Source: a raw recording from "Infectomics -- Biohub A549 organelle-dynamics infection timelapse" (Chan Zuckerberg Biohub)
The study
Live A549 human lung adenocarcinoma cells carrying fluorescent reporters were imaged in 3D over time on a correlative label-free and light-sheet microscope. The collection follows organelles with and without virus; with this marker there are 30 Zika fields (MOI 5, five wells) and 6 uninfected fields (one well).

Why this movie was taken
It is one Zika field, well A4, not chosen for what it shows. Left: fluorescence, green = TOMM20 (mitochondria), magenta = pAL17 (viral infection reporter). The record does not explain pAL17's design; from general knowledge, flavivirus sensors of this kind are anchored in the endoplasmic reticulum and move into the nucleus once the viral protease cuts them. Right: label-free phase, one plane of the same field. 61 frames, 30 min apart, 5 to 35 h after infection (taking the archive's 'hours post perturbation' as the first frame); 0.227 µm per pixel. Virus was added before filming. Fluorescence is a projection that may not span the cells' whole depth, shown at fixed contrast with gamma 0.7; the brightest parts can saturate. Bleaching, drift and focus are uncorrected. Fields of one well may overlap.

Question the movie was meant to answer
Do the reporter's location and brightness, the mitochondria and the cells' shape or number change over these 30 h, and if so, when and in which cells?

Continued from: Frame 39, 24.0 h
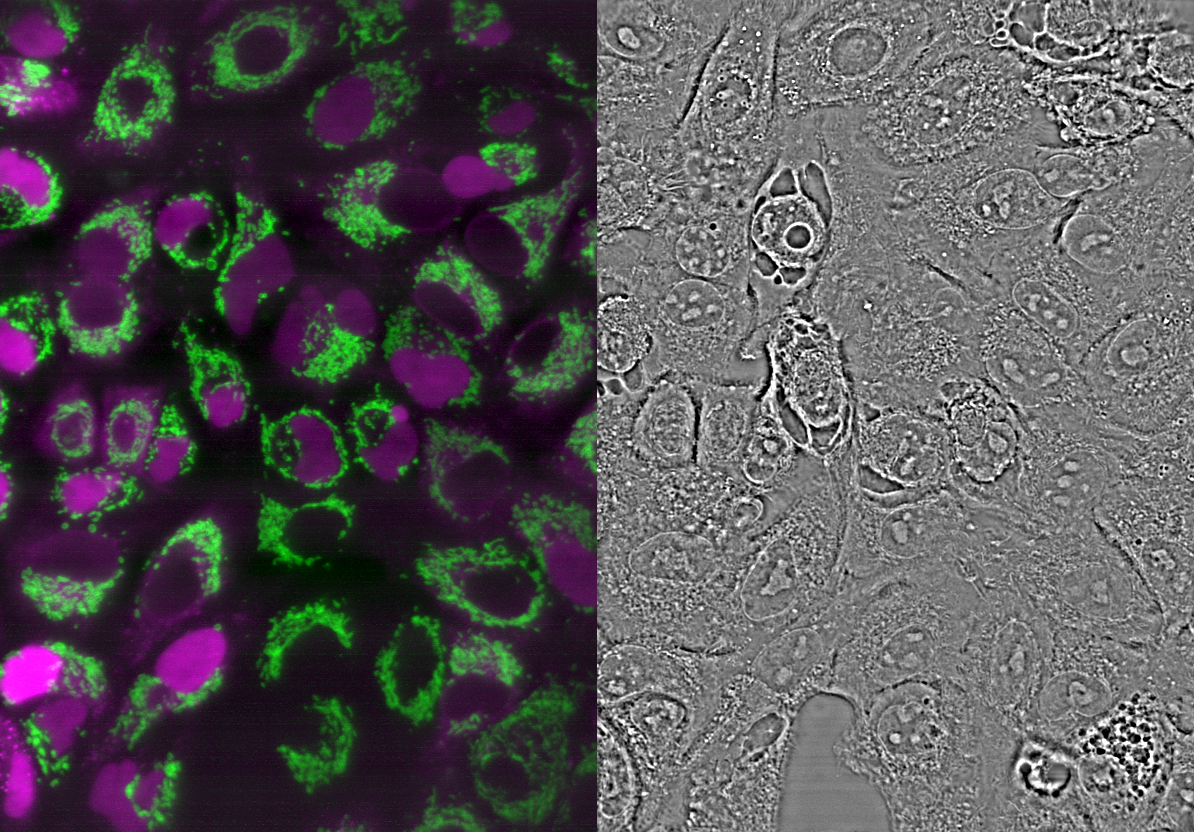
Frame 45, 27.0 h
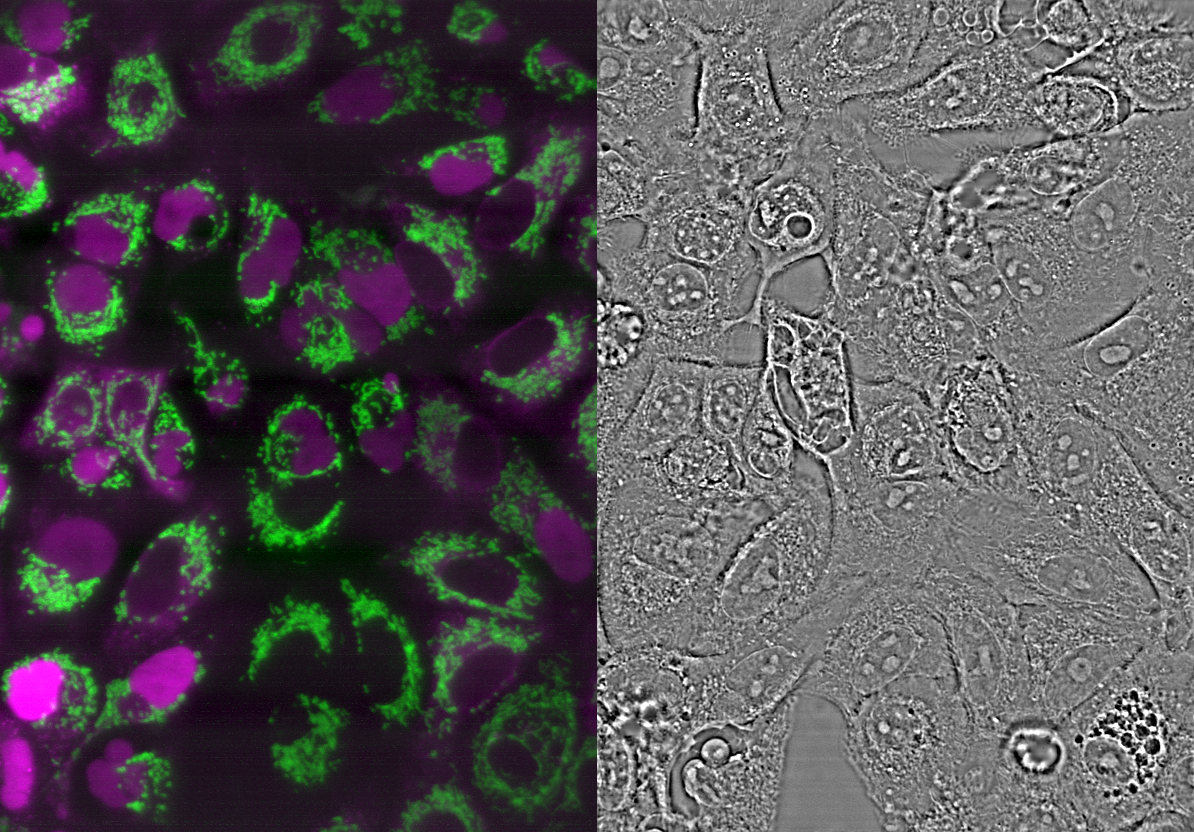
Cell death and later reporter release both extend through the field. An upper-middle cell with only weak nuclear pAL17 goes from spread at 24.5 h to a blebbing cluster at 25.0 h, and loses its TOMM20 pattern by 25.5 h. Such speed suggests apoptosis with blebbing, but its weak reporter leaves a viral cause unproven. A pAL17-positive cell under the brightest lower-left cell loses its nucleus and mitochondria equally abruptly at 26.0 h. The left-edge cell below the cluster, bright for hours, collapses after 26.5 h into blebs and a small pAL17-positive remnant. Its earlier vacuoles make virus-induced death likely.

The spread cell in the lower left half, with one-sided mitochondria, about doubles its nuclear pAL17 between 24 and 27 h without rounding, which favours delayed cleavage. So do the two left-hand daughters of the division near 20 h, whose nuclei also double. By contrast, the recently divided hazy pair respreads its mitochondrial rings into networks while pAL17 stays largely cytoplasmic, as expected of uncut reporter.

The compact candidate survives with fewer marginal vacuoles, and the upper-right angular cell loses its coarse ones by 24.5 h, so vacuolation can partly reverse; the narrow cell keeps vacuolating and loses mitochondrial area. The central daughter's nucleus remains multilobed. The pAL17-poor cells retain orderly mitochondrial arcs.

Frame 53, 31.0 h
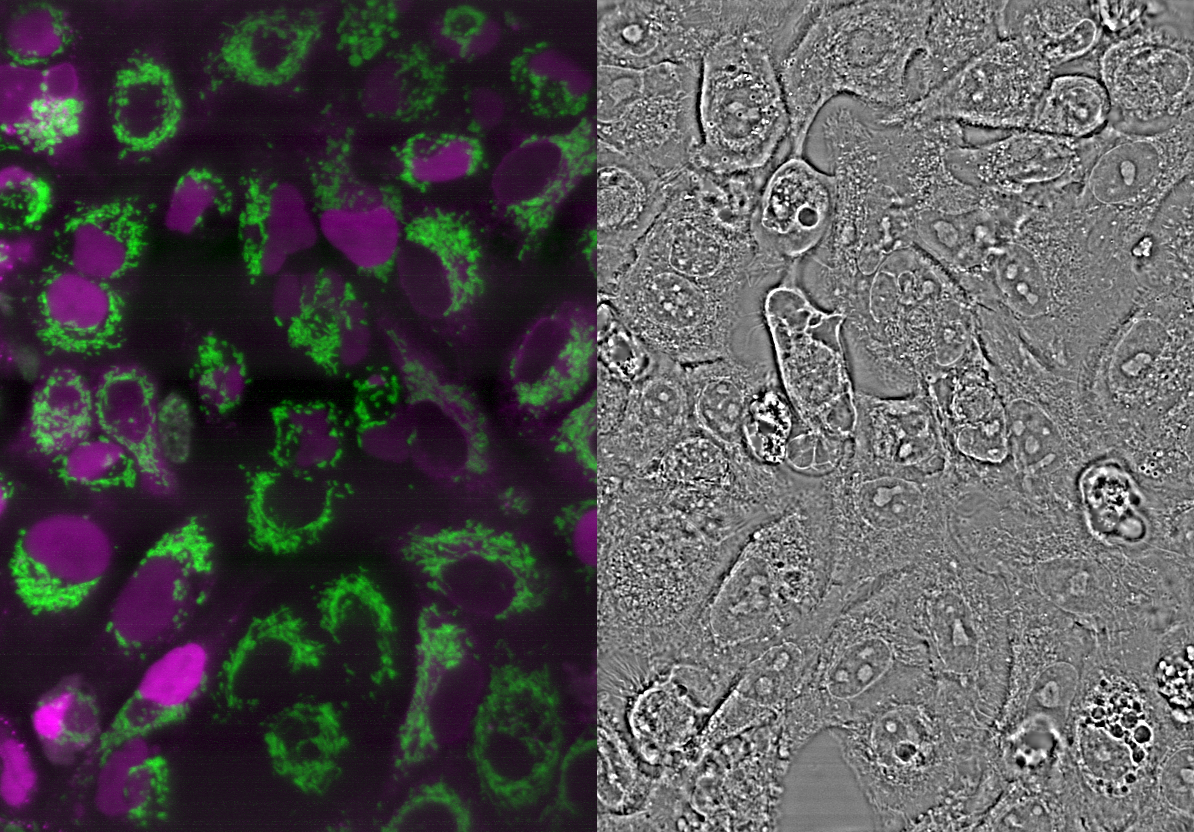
Reporter-positive cells die one after another while delayed reporter release continues. A cell beside the hazy pair, one of the moderately bright row, is intact at 27.5 h, but by 28.0 h it is blebbed and refractile, then its TOMM20 blurs; it persists as a faint ghost, so its membranes probably failed. A right-hand cell that probably carried nuclear pAL17 also blebs by 28.0 h, then condenses to a compact remnant. Apoptosis fits both, though the viral cause is inferred.

The brightest lower-left cell, its nucleus saturated for about 13 h, is ringed by vacuoles by 28.0 h and collapses after 30.5 h: its reporter shrinks to an irregular mass as TOMM20 turns diffuse. This links strong nuclear signal to death more firmly, but its bright, oval neighbour still survives attached.

The less bright oval spread cell nearby gains nuclear pAL17 gradually without rounding, favouring new cleavage. The narrow cell's mitochondria cluster more densely and its nucleus brightens slightly by 28.5–29.0 h, then both shrink again, so its earlier mitochondrial loss partly reflected shape. No clear mitosis appears, and the pAL17-poor cells keep orderly mitochondrial arcs.

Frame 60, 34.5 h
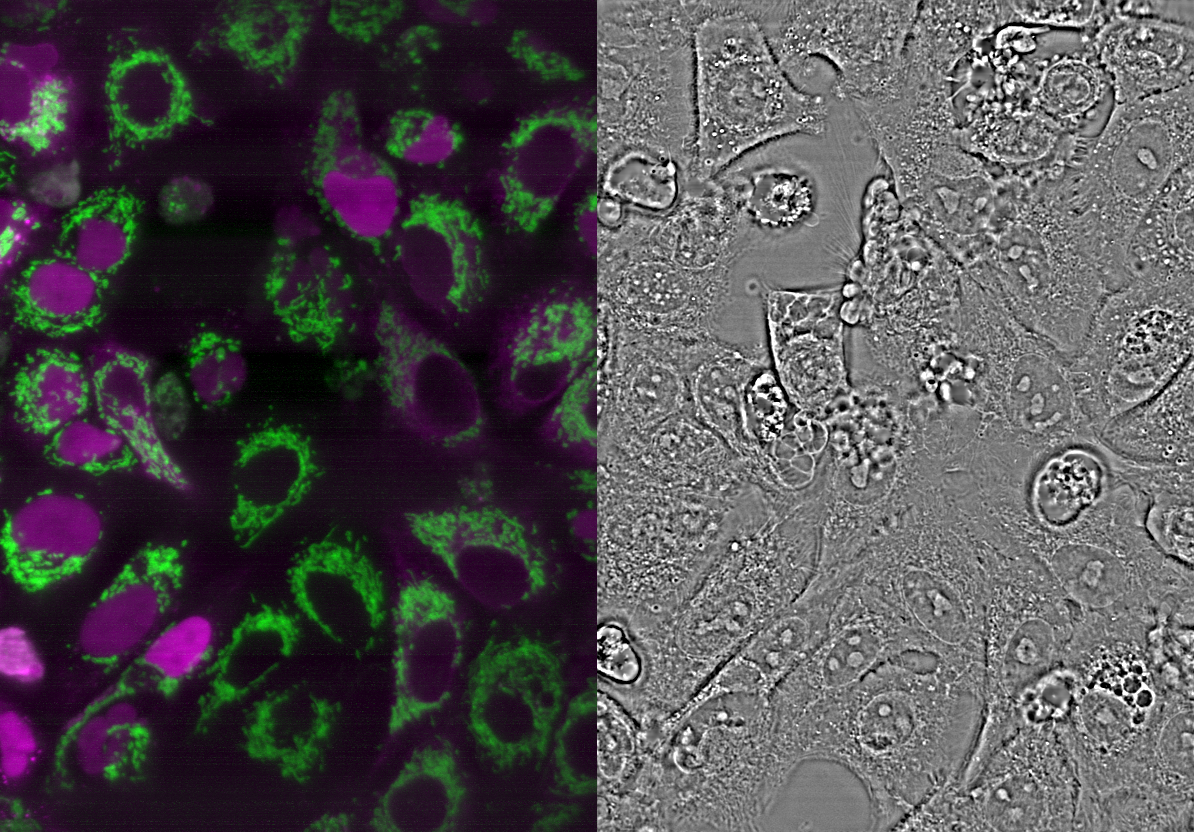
Death now sweeps through many reporter-positive cells, mostly ones already damaged, while pAL17-poor neighbours stay healthy. In the row below the central daughters, the sister cells whose nuclei lobed together near 18 h die in sequence: one breaks into blebs by 32.5 h, its sister by 33.5 h, and TOMM20 pattern and nuclear pAL17 then fade. The compact candidate also blebs by 32.5 h and ends as a hazy remnant, so its survival was a delay of about a day between probable cleavage and death. The cluster's last member, at the left edge, turns to a hazy blebbed remnant at the same time. Two cells fail with less warning: a weakly positive upper cell, spread at 31.0 h, is blebs at 31.5 h, and one above the central multilobed daughter goes from spread to blebbing after 34.0 h. The abrupt blebbing suggests apoptosis, with infection the likely trigger.

Bright nuclei do not set the timing: the brightest lower-left survivor keeps its mitochondria and draws out a process, and the spread oval cell stays intact. A right-edge cell newly vacuolates. One hazy daughter's nucleus may be gaining pAL17, though its mitochondria have also moved aside. A cell with a dark nucleus keeps its mitochondrial ring while shifting toward the dead pair's space.

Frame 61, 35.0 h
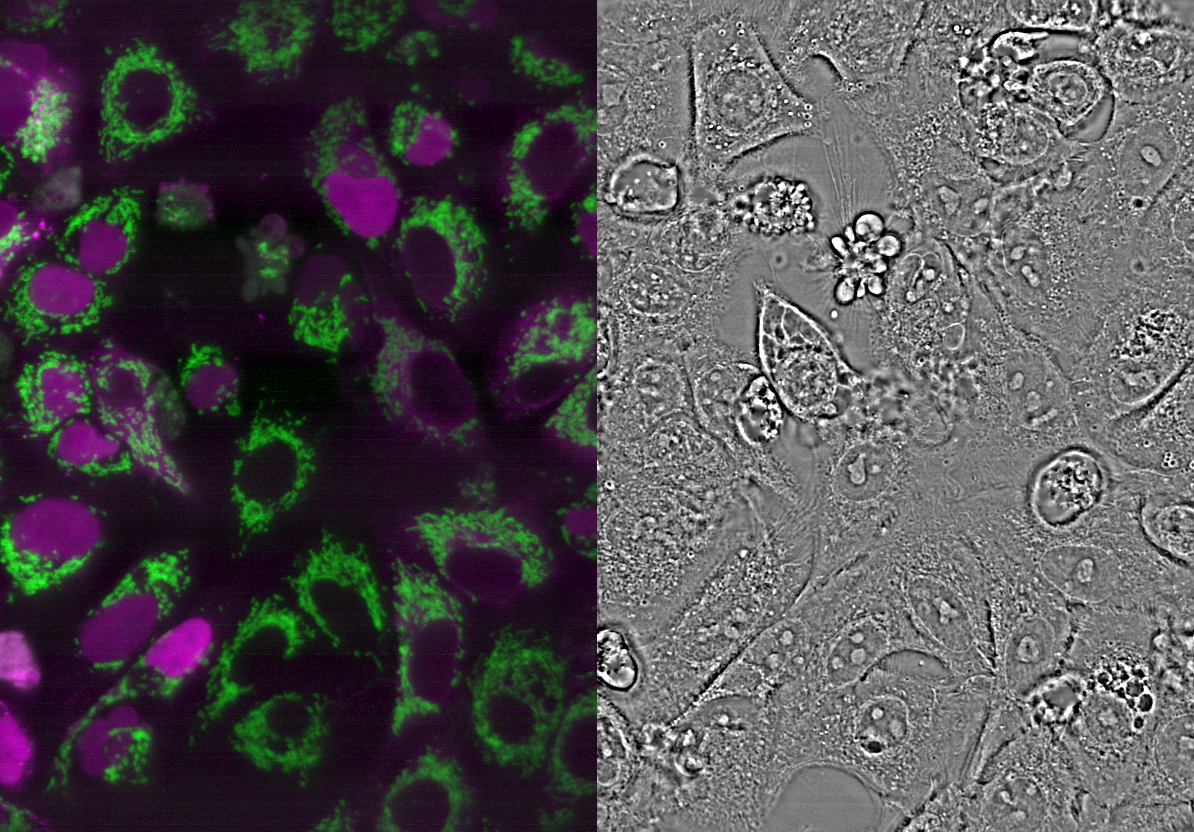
Another reporter-positive cell completes its collapse, leaving its neighbour alive. The cell above the multilobed central daughter, spread until 34.0 h and blebbing at 34.5 h, is now a compact rosette of blebs with blurred TOMM20 and weak pAL17. This fits actomyosin-driven apoptotic blebbing, probably triggered by infection. The daughter's mitochondria, previously mixed with the dying cell's in projection, now form distinct short threads below its faint nucleus.

The narrow cell contracts from a broad sheet to a pointed, vacuole-filled body, yet keeps nuclear pAL17 and clumped mitochondria, so it is stressed but not dead. Remains of the dead pair fade or drift away, uncovering the dark-nucleus cell's intact mitochondrial ring.

Over 30 h, likely reporter cleavage was patchy and staggered, while vacuolation and death clustered late, mostly in reporter-positive cells. Mitochondria fragmented during mitosis or in failing cells, not field-wide. The bright lower-left survivor shows that nuclear reporter does not fix death's timing, and pAL17-poor cells cannot be called uninfected.

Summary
Zika virus translates and copies its RNA on remodelled ER. If pAL17 is a typical ER-anchored sensor, the viral NS2B-NS3 protease frees its fluorescent part to enter the nucleus. At 5 h, pAL17 lay in cytoplasm, puncta and moderately in many nuclei, as in uninfected fields, while TOMM20 marked mostly threadlike mitochondria. Until about 15.5 h, division and migration dominated; nuclear signal fell at mitosis and returned afterwards without needing cleavage. From 7.5–11 h, a small upper-left cluster gained bright nuclei, the first likely reporter release; left-edge and lower-left-edge cells followed from about 12–15 h, an oval lower-left cell slowly from about 15 h, and several others from about 24 h. Nuclear lobing and vacuolation appeared from about 17.5–20 h, probably from ER remodelling, though stress could contribute. Reporter-positive cells began collapsing near 21 h, and more blebbed and died until 35 h, often after vacuolation; apoptosis and the paraptosis-like death described for Zika (PMC6971992) cannot be separated here. I saw no clear division after 24 h, whereas mitosis continued to 35 h in uninfected fields. Mitochondria fragmented during mitosis and rebuilt within about an hour, but lost their pattern in dying cells; many survivors kept orderly networks.

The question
Yes, in a subset of cells. Nuclear pAL17 rose patchily: in the upper-left cluster by 11–13.5 h, at the left and lower-left edges by 13.5–17.5 h, and in further left-hand cells by 24–28 h. Three uninfected fields showed no such late bright nuclei: smooth, reporter-rich areas covered under 1% of each from 23 h, but about 2–4% in this field and in one from another Zika well. Cytoplasmic pAL17 roughly halved by about 13–14 h with or without virus, so that fading is not an infection response. Mitochondria changed by cell rather than field-wide: short pieces at mitosis (12.0 h) and diffuse signal at death (21.5, 33–35 h). Cells rounded and vacuolated mainly from 17.5–20 h. Division added cells (6.0, 9.5, 24.0 h) and death removed them from about 21 h; migration and drift prevent a net count. Two uninfected fields filled in and showed no comparable vacuolation or wave of death. They come from a single well, and no independent viral marker was filmed, so infection of each cell remains inferred.

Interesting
1. Bright nuclei preceded death by very different times: about 12–14 h in the upper-left neighbour (collapsed by 21.5 h) and the left-edge cell (27 h), about 19 h in the brightest lower-left cell (31 h) and about 25 h in the compact cell (32.5 h); an oval lower-left cell whose nucleus rose from about 15 h was alive at 35 h. Cells may differ in death threshold or viral load. The spread is fairly certain, its cause unknown. Track single cells with a caspase sensor, then stain viral RNA and protein.

2. The compact cell's marginal vacuoles shrank by 27 h after swelling, and the upper-right angular cell lost its coarse vacuoles by 24.5 h, so vacuolation may be partly reversible before death. I am moderately confident of the shrinkage, but not of the vacuoles' origin. Image ER-lumen and endosome markers, with correlative electron microscopy.

3. Two sisters born near 12.5 h lobed their nuclei together near 18 h, vacuolated together and died within about an hour of each other (32.5 and 33.5 h). They may have inherited the same viral load from an already infected mother, or shared cell state; one pair could also be chance. Compare death times of sisters with unrelated neighbours across the Zika fields.

